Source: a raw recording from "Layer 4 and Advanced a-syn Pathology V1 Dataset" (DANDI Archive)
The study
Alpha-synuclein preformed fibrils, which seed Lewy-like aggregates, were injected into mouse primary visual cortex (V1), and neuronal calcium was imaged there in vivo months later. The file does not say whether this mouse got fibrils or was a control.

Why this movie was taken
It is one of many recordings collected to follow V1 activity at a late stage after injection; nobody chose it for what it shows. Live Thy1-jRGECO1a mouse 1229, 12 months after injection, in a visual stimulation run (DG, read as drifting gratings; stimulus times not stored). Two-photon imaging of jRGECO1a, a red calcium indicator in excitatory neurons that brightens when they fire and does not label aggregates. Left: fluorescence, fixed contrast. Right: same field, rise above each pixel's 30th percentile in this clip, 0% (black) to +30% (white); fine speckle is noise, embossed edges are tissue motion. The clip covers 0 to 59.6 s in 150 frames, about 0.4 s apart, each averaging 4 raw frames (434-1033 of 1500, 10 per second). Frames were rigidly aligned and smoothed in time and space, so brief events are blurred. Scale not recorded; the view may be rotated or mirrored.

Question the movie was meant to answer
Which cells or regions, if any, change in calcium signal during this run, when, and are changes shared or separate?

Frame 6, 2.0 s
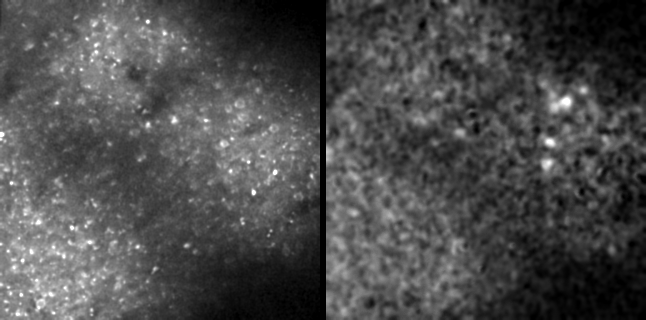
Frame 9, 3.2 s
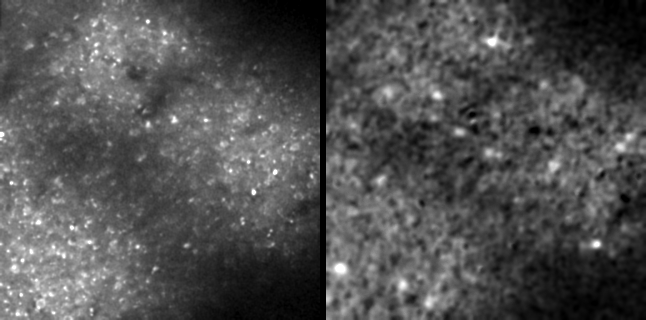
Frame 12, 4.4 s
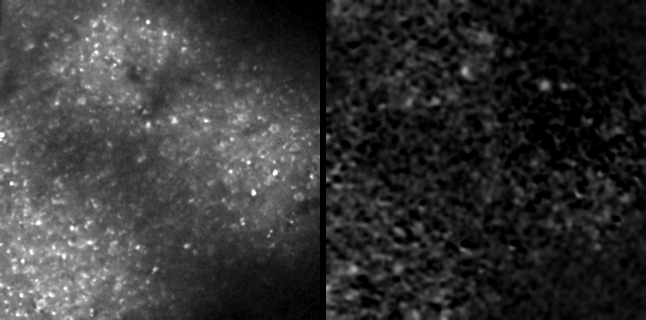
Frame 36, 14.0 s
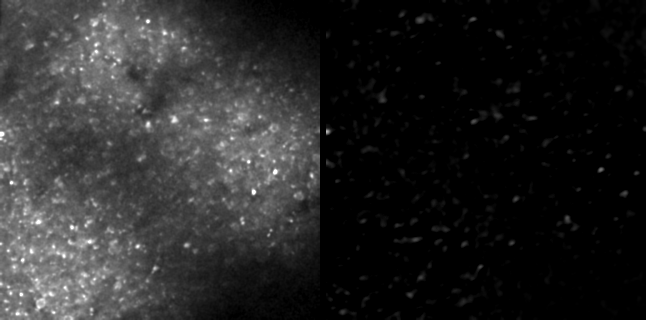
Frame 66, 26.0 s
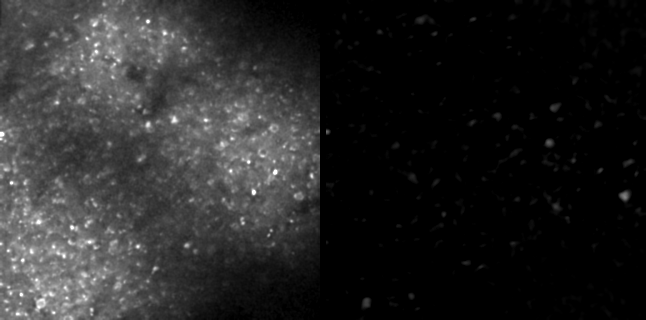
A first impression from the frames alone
The same ordered sequence of cells appears twice, 24 s apart. Seen: the border site is bright at 3.2 s, a third-territory cell at 4.8-5.2 s, and an across-band spot at 6.8 s. Matching positions then light in the same order at 27.2, 28.8 and 30.4 s. A further third-territory site is bright at 8.4 s and again at 32.4 s, which would make four steps at one lag. The notes describe these events singly and never link them. Inference: a lag of six 4 s cycles fits a repeated block of gratings read out by differently tuned cells. An internally generated recurring sequence is a less likely alternative. The sampled frames could favour chance matches, since some sites also fire at other times (border site at 35.6 and 47.6 s, across-band spot at 34.0 s).

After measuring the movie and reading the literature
Repeated firing order is probably a coincidence
Four spots in a mouse's visual cortex lit up twice in the same order 24 seconds apart, but most other active spots did not repeat with them and shuffled data often give an equally long match, so it is probably a chance alignment of separate responses sharing a four-second rhythm.

What could not be tested comes first. Stimulus times are not stored and only 60 s of the 150 s recording was available, so the stimulus order remains unknown.

What is seen: four of four spots brighten at 3.2, 5.2, 6.8 and 8.0 s, and the same four, within about 1 px, brighten again at 27.6, 28.8, 30.8 and 32.8 s, each by 13-22% over surround. The order is the same. It is not motion, neuropil or duplicated frames. Frame averaging and smoothing cannot create it, although they make near-equal lags easier to find.

The interpretation, a repeated stimulus block, is not supported. None of the four sites repeats on a third pass at +48 s. Of 53 sites active in the first pass, 44 do not fire again at +24 s; 9 do, as against 10 at +32 s. Over the whole movie, refiring at 24 s is ordinary (16 pairs, 14.2 expected), as is trial similarity (p 0.20-0.30). In four grating runs the best trial lag was 32, 28, 20 and 36-40 s, more like a shuffled order than a 24 s block.

How surprising is the match? Chains of four or more ordered steps, at some lag and window, arise in 21-43% of shuffles that keep each cell's 4 s phase (z>4 or z>5; all of them at z>3) and in 44-62% of joint trial shuffles. The sites also fire often outside the pattern. Across five other movies, none has a chain beyond its null.

Evidence against my reading: had 24 s been chosen beforehand, p would be 0.01-0.03 under per-cell shuffling or 0.065-0.095 under joint shuffling, and this window alone gives 0.003. Its refiring is the second highest of eleven lags. Two other movies have nominal p below 0.06 at 24 s, one of them spontaneous. The whole-population correlation finds no repeat (r = -0.033), but it catches a planted repeat in 5% of sites only 10% of the time, so a sparse recurrence of a few gratings remains possible (about 23%).

The solid result is the rhythm: a 4 s cycle in four of four grating runs from three mice, weak in one, and in neither of two spontaneous runs. That it is the grating cycle is inferred. A shared clock puts many events at lags that are multiples of 4 s, so ordered matches are easy to find.

Tuned grating responses in this mouse line are published (PMC6181368), and chance repeats are an old dispute (PMC2599887). Nothing new is established. The stimulus log would settle it.

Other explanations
(a) A few gratings recurred 24 s apart by chance in a shuffled order and drove the same tuned cells: about 23%. For: 4 s rhythm in 4 of 4 grating runs and 0 of 2 spontaneous runs (ROI power ratio 4.06, 2.91, 3.57, 2.13 against 0.98, 1.06); 9 of 53 sites refire; some trial pairs are alike (36 and 56 s r 0.21; 8 and 40 s r 0.17). Against: those pairs are 20 and 32 s apart, and 0 of the 4 matched moments is unusually alike. Sparse responses could hide it.
(b) A fixed block of gratings repeating every 24 s, the first reader's preferred reading: about 4%. Against: 0 of 4 sites in a third pass, no preferred 24 s lag; best trial lags are 32, 28, 20 and 36-40 s across four grating runs.
(c) An internally generated sequence: about 2%. Against: no chain beyond shuffles here or in 2 of 2 spontaneous runs. Sparse or faster sequences are not excluded.
(d) Artefact: about 1%. Spliced frames: frame means differ between passes. Motion or neuropil: 4 of 4 sites survive surround subtraction at about 1 px registration. Averaging 4 raw frames and smoothing 1-2-1 in time cannot make a spot fire, but they widen events and so make near-coincident lags easier to match; reading sampled frames favours matches; the 60 s excerpt holds about 15 cycles and allows only one full second lap.

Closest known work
Nearest opened: PMC6181368 (passages): Thy1-jRGECO1a mice, V1 two-photon, gratings in 8 directions; the Fig. 3b caption describes single-trial and averaged responses of three neurons. Same: indicator line, area, tuned responses. Differs: not a fibril study, no sequence or lag analysis in passages read.
PMC2599887 (opened, a check, passages): repeated synaptic-input patterns against surrogates and the dispute with Mokeichev et al. 2007. Same: do repeats exceed chance, and how strict is the shuffle. Differs: intracellular, millisecond scale; it concludes some repeats exceed chance.
PMC8643497 (opened, a check, passages): striatal fibrils, somatosensory cortex, raised activity and synchrony. Differs: area, indicator, no gratings.
PMC8376248 (not opened, abstract): stable ensembles in mouse visual cortex; not ordered sequences.
Left as new: nothing established.

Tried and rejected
Similarity-lag curves: peaks at every multiple of 4 s; 24 s is ordinary (0.085 against 0.138 at 31.6 s). Trial-by-trial lag tests at four cycle phases: the best lags have max-corrected p of 0.022-0.133 (653, 32 s), 0.007-0.027 (655, 28 s) and 0.024-0.042 (690, 20 s). They differ between movies, so I treat them as a hint of a shuffled order. Nominal p at 24 s is 0.03-0.046 in 655, same mouse, and 0.014-0.058 in spontaneous run 687; uncorrected over lags, and one is without gratings. Border-site events as one preferred stimulus: population correlations among five events 0.24 at most, mostly near 0. An earlier draft said a 10% planted repeat would be seen; per-run detection is 76% at 10% and 10% at 5%, so that claim is narrowed here.

